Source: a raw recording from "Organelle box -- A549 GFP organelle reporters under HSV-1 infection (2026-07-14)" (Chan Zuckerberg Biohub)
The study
Live A549 human lung adenocarcinoma cells, each well carrying one GFP-tagged organelle marker, were left uninfected or infected with mCherry-tagged herpes simplex virus 1 (HSV-1) at MOI 3, and imaged on a spinning-disk confocal every 3 hours.

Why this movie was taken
It is one uninfected control field (well A5) out of 18 control and 32 infected fields for this marker, collected for comparison with infection. Nobody chose it for what it shows, and it may be uneventful. Top left: GFP-tagged PNPLA2, a marker for lipid droplets, as a maximum projection that may not span the cells' whole depth. Top right: label-free phase, one plane. Bottom left: the virus's mCherry channel, one plane; no virus was added here. Bottom right: Hoechst (DNA), one plane. There are 7 frames, at 0, 3, 6, 9, 12, 15 and 18 h after virus was added to the infected wells; 0.351 µm per pixel. Cells can move, divide or detach unseen between frames. Fluorescence is shown with gamma 0.7 and fixed contrast; the brightest parts can saturate. Bleaching, drift and focus are uncorrected. Fields of one well may overlap and are not independent replicates.

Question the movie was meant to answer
Without virus, do the PNPLA2 signal, the cells and their nuclei change over 18 h, and if so how?

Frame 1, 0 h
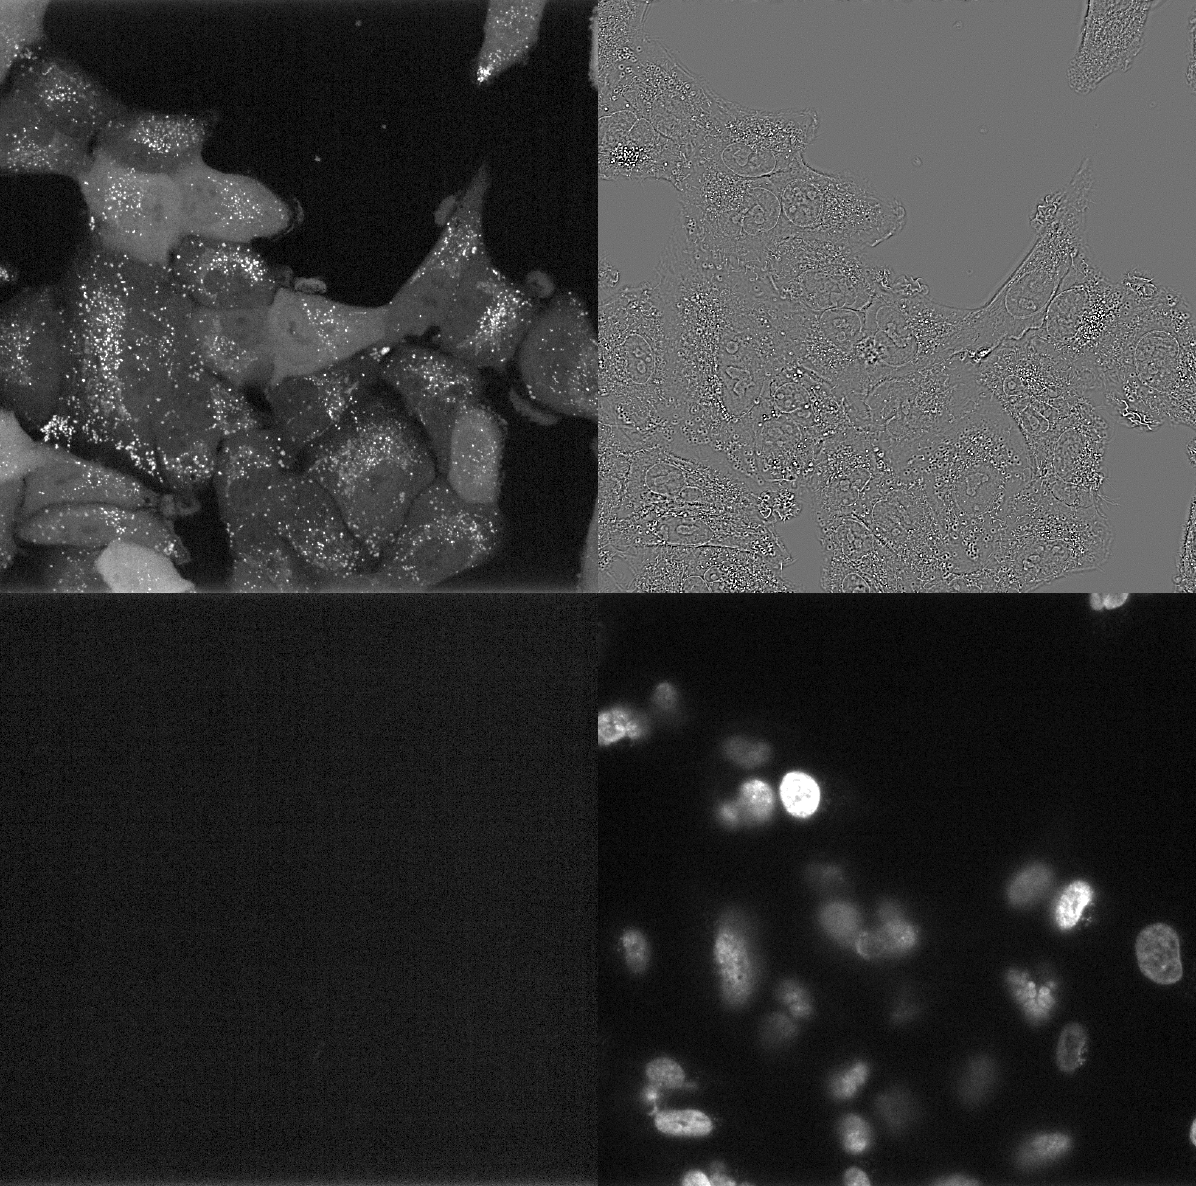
These A549 cells, an epithelial line derived from lung adenocarcinoma, store surplus fatty acids as triglyceride in lipid droplets. PNPLA2 (ATGL) is the lipase that takes the first fatty acid off that triglyceride. From other work, it moves between the cytosol and ER and the droplet surface, where CGI-58 activates it and G0S2 restrains it, so its puncta report enzyme recruitment rather than lipid content or lipolysis rate. This uninfected field asks how much the marker, cells and nuclei change over 18 h on their own, the baseline for judging HSV-1.

At the start, the cells form a spread, adherent island with open space beside it, and they hold many small PNPLA2 puncta, often clustered near the nucleus or along one side, over a diffuse pool that is probably cytosolic. That pool differs strongly between neighbours, and some of the brightest cells show few puncta, probably because expression varies and excess enzyme outnumbers droplet binding sites. The mCherry channel shows no cell-shaped signal, as expected without virus. Most nuclei are oval interphase nuclei, but several are lobed or have small DNA bodies beside them, possibly micronuclei, so irregular nuclei exist here without infection. Hoechst brightness varies partly because one plane cuts nuclei at different heights.

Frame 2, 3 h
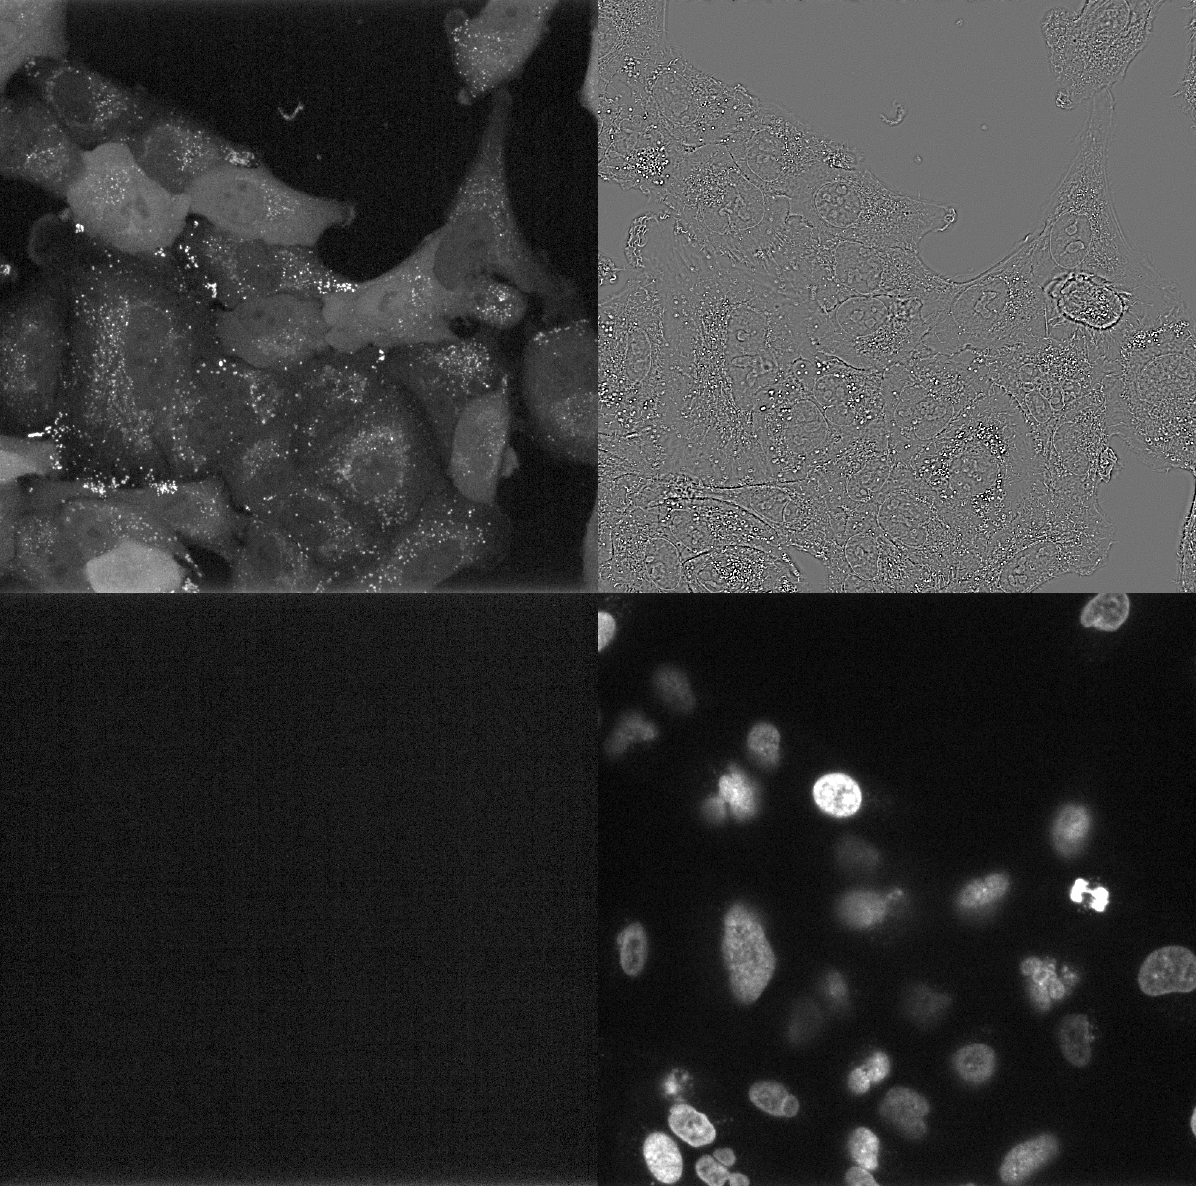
PNPLA2 loses brightness at puncta across the field within these first 3 h, without virus. Summed puncta signal falls by about 40% and the brightest puncta drop from about 560 to 220, while the diffuse signal summed over the field stays level and the spots stay equally sharp. Blur or uniform bleaching would therefore not explain it well; the enzyme has probably left many droplets, or the droplets carrying it have shrunk. The large cell that held a dense band shows this clearly: the band is still there, but its puncta are about half as bright. Bright clusters persist at several cell borders, some of them at its lower margin since 0 h.

Cells at the island's margin migrate and spread: the spindle-shaped cell now reaches toward the isolated cell beyond the edge, and open space shrinks from about 29% to 21% of the field.

Near the spindle-shaped cell, one cell has rounded up on retraction fibres, and its DNA has condensed into two intense masses about 8 µm apart, joined by a strand. It probably came from the bright, speck-flanked nucleus there at 0 h. Anaphase with a chromatin bridge would fit, and in HeLa cells such bridges can produce micronuclei [PMC2851613]; early apoptosis remains possible. One nucleus is clearly split into many lobes in a flat cell, favouring multinucleation or micronucleation over apoptosis. A clumped, speckled DNA body near the large cell's lower margin probably belongs to a dying cell. mCherry stays blank.

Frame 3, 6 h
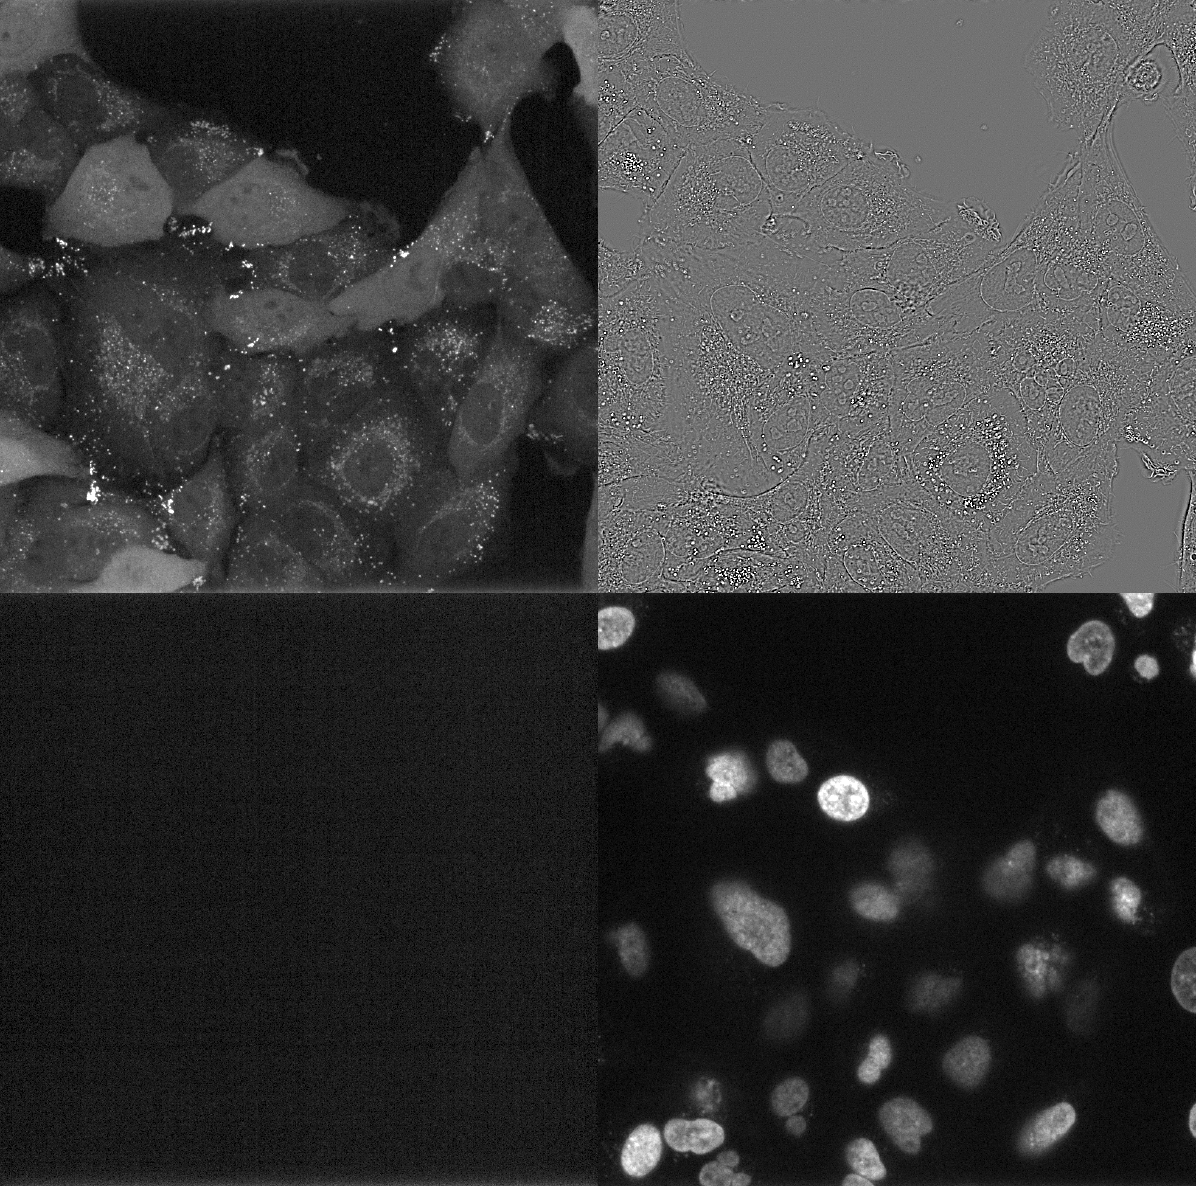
The condensed cell beside the spindle-shaped cell has most likely divided. Its rounded body is gone, and two smaller, decondensed nuclei now flank its former position in flattened cytoplasm, which favours anaphase over apoptosis. Fine Hoechst specks lie beside one daughter in its granular, puncta-rich zone. Similar specks flanked the mother's nucleus before division, so they need not be chromatin lost during it; mitochondrial DNA or dye in lysosomes would also fit.

PNPLA2 keeps dimming at puncta: their summed signal is now about half that at 0 h. In the large cell the band has gathered into a patch beside the nucleus, but its puncta are dimmer than at 3 h, so the enzyme signal is lost as well as moved. Another cell has drawn its puncta into a tighter ring around the nucleus. They follow the same ring of refractile granules that phase shows there, as expected if the enzyme sits on lipid droplets. Microtubule motors probably drive this clustering.

The spindle-shaped cell has broadened but keeps contact with its neighbour across the gap. Beside that neighbour lies a small round body with compact DNA and little PNPLA2 signal, perhaps a dying cell that drifted in. mCherry remains blank.

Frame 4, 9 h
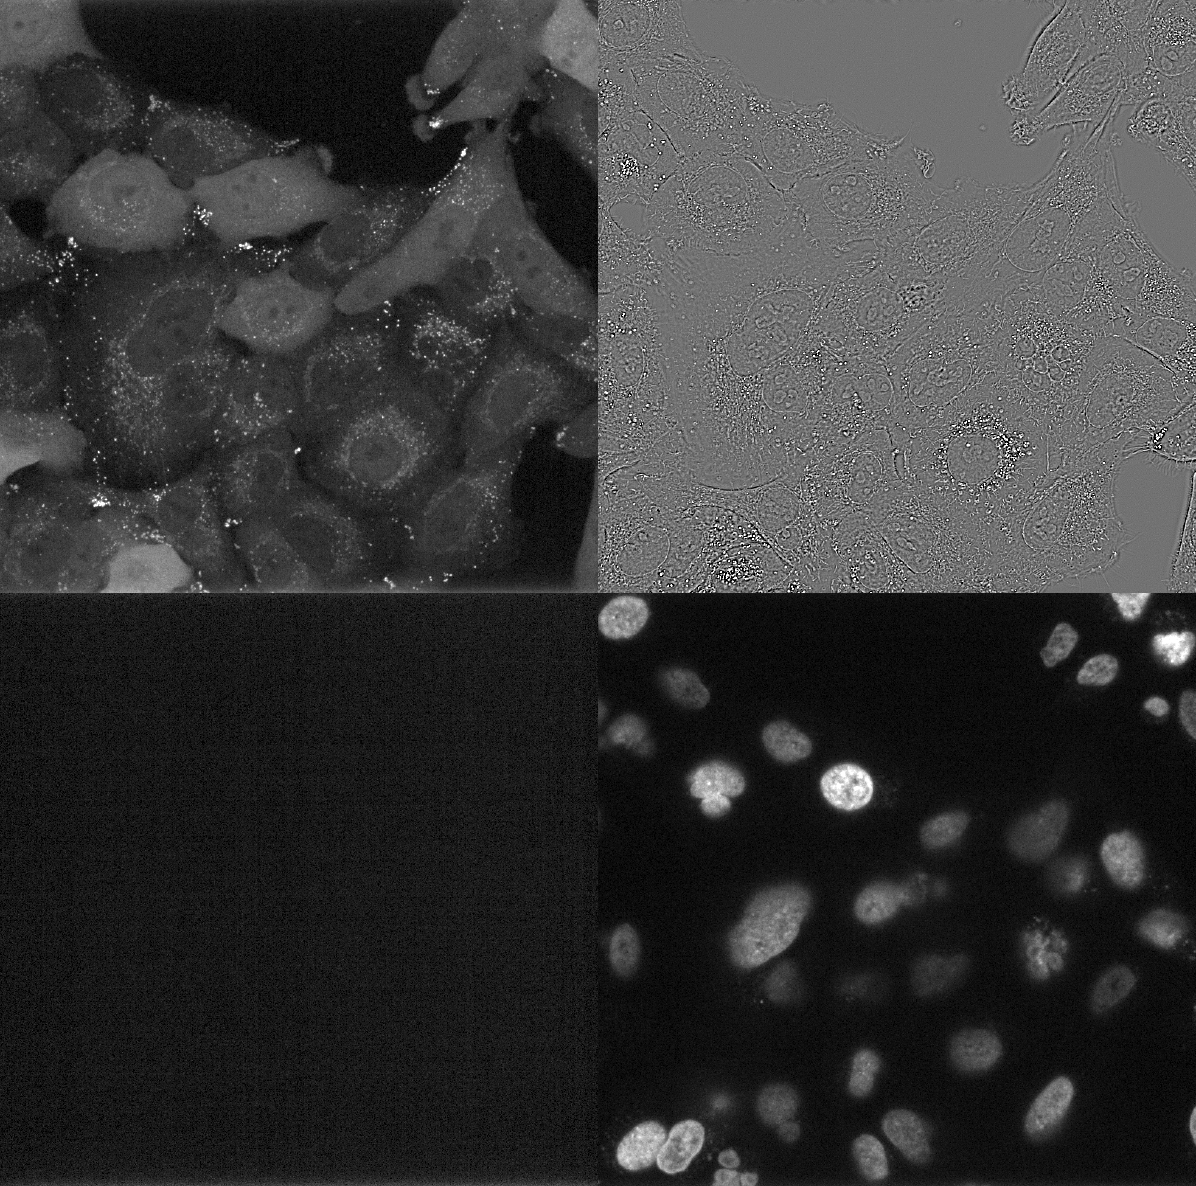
The isolated cell beyond the island's edge has most likely divided. Its single indented nucleus of about 250 µm² has been replaced by two decondensed nuclei of about 135 µm² each, in two narrow cells lying side by side, still in contact with the spindle-shaped cell. Their ruffled, blunt ends, each with bright PNPLA2 puncta near the tip, suggest daughters respreading after mitosis, which passed unseen between frames.

In the large cell, the elongated nucleus has turned or reshaped, and puncta remain concentrated on one side of it, probably near the microtubule-organising centre. The ringed cell keeps its puncta and refractile granules around the nucleus, so that arrangement lasts for hours. Several border clusters have shrunk or moved, and puncta across the field are slightly dimmer again.

The cell with the many-lobed nucleus, whose separate lobes were already distinct at 3 h, stays flat and rich in puncta, so it tolerates this nuclear shape. The suspected dying body has lost its round outline and presses against an incoming cell, but it remains a compact, frothy mass with bleb-like edges. Its DNA has shrunk from about 70 to 60 µm² and flattened on one side, so death remains likely. mCherry remains blank.

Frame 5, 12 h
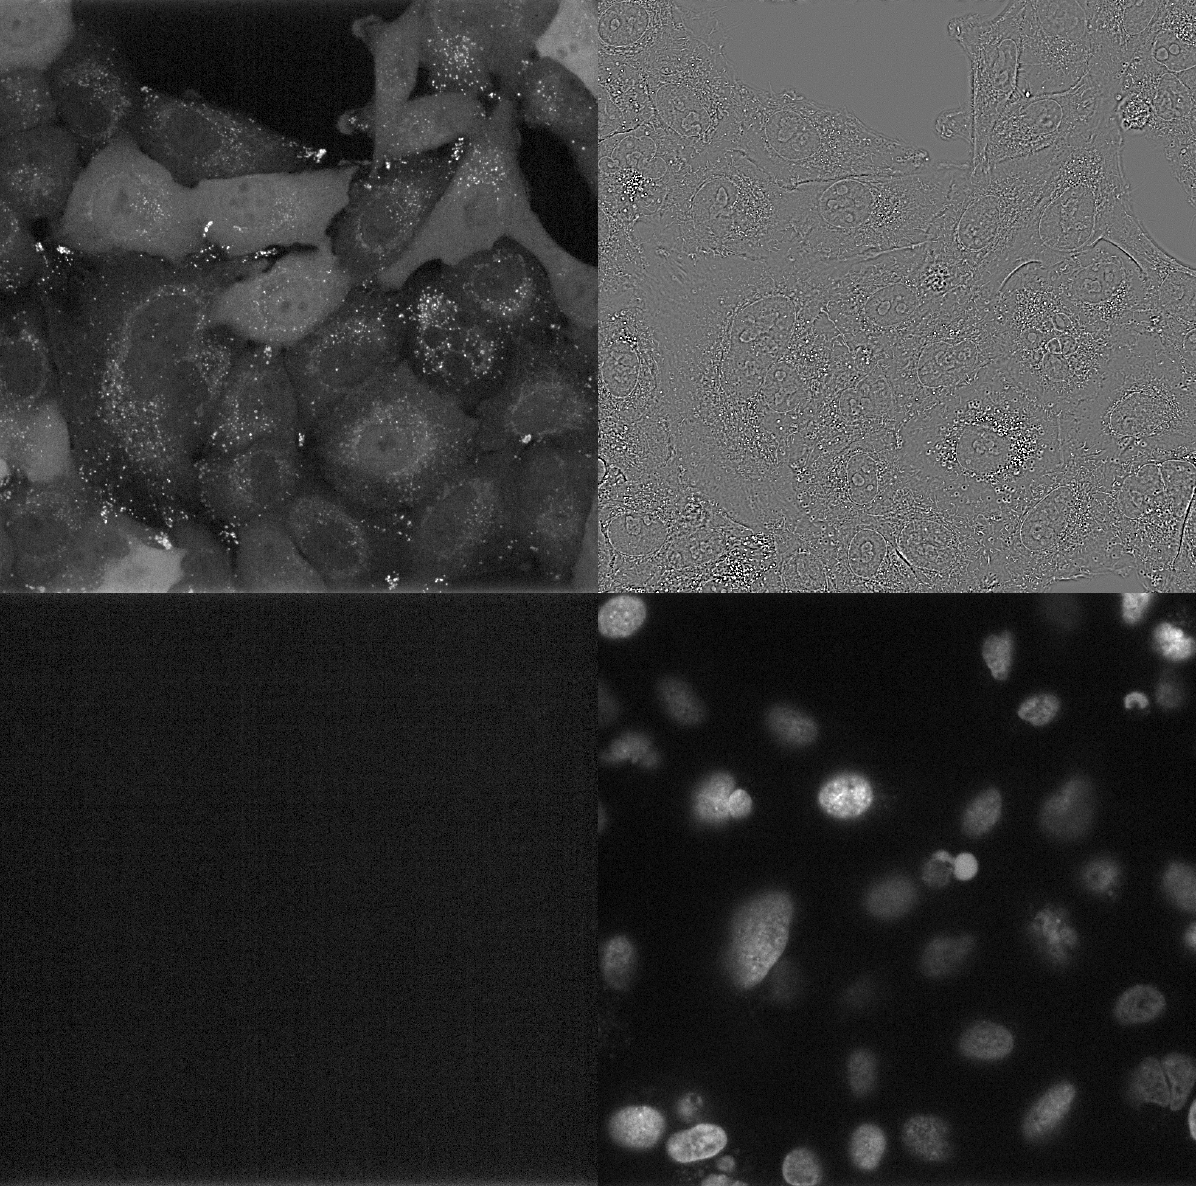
Cells at the island's margin are closing the open space, now about 7% of the field. The two daughters have separated and moved inward, and one stretches along the gap while a neighbour extends a pointed tip toward it, with bright PNPLA2 puncta near the end. Other cells have entered beyond them, and a cell with a cleft or paired nucleus now fills much of another opening; two nuclei pressed together, as after failed cytokinesis, would fit.

Some cells are probably dying without virus. The suspected dying body is again rounded and granular, and its DNA has become a crescent, as in apoptotic chromatin collapse. A second granular body, present since 0 h beside faint DNA rings and specks, now shows a smooth, dense DNA sphere about 10 µm across next to a fainter lobed mass. This suggests collapsed chromatin, perhaps inside a neighbour that engulfed it. A faint blur there at 9 h means focus may have revealed the sphere rather than death having just occurred.

The cell with the fragmented nucleus stays flat, and its PNPLA2 puncta have become brighter and more numerous around the lobes, although most of the field has dimmed since 0 h. In the ringed cell the puncta ring has loosened, but the refractile granules remain. mCherry stays blank.

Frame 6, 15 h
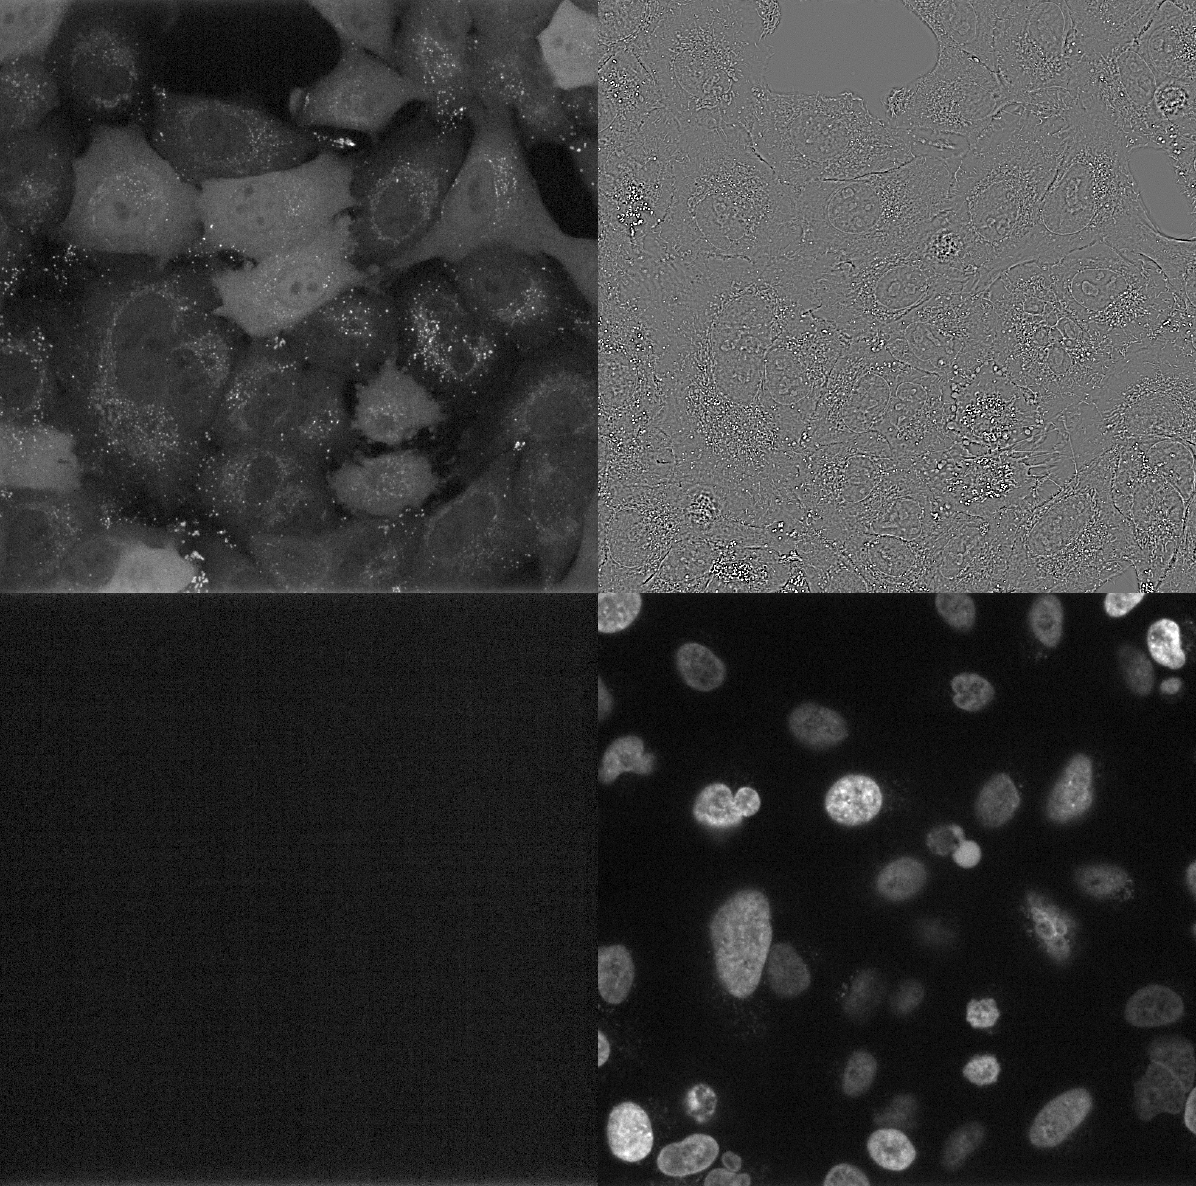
The cell with the ring of refractile granules has most likely divided. Its oval nucleus of about 220 µm² and its ring are gone, and two short cells lie in its place, each with a bright, crinkled nucleus of about 115 µm², typical of late telophase or very early G1, before chromatin fully decondenses. Phase shows refractile granules in both, so these were shared between them, and thin fibres reaching to the surrounding substrate suggest they are only starting to respread. PNPLA2 puncta follow the granules less closely than before division. The daughters' stronger diffuse PNPLA2 signal may reflect contracted cell bodies or enzyme released from droplets; this frame cannot separate them. The ring's loosening at 12 h may have been early preparation for mitosis.

The cell with the fragmented nucleus remains flat, its rim-bright lobes in focus again. The granular body with the dense DNA sphere persists. Near the large cell's lower margin, the clumped DNA body that has been there since early in the movie comes back into sharp view in a granular mass, so it is probably an old death rather than a new one. Marginal cells have narrowed the open space to about 3% of the field. Many nuclei look sharper, probably from focus. mCherry stays blank.

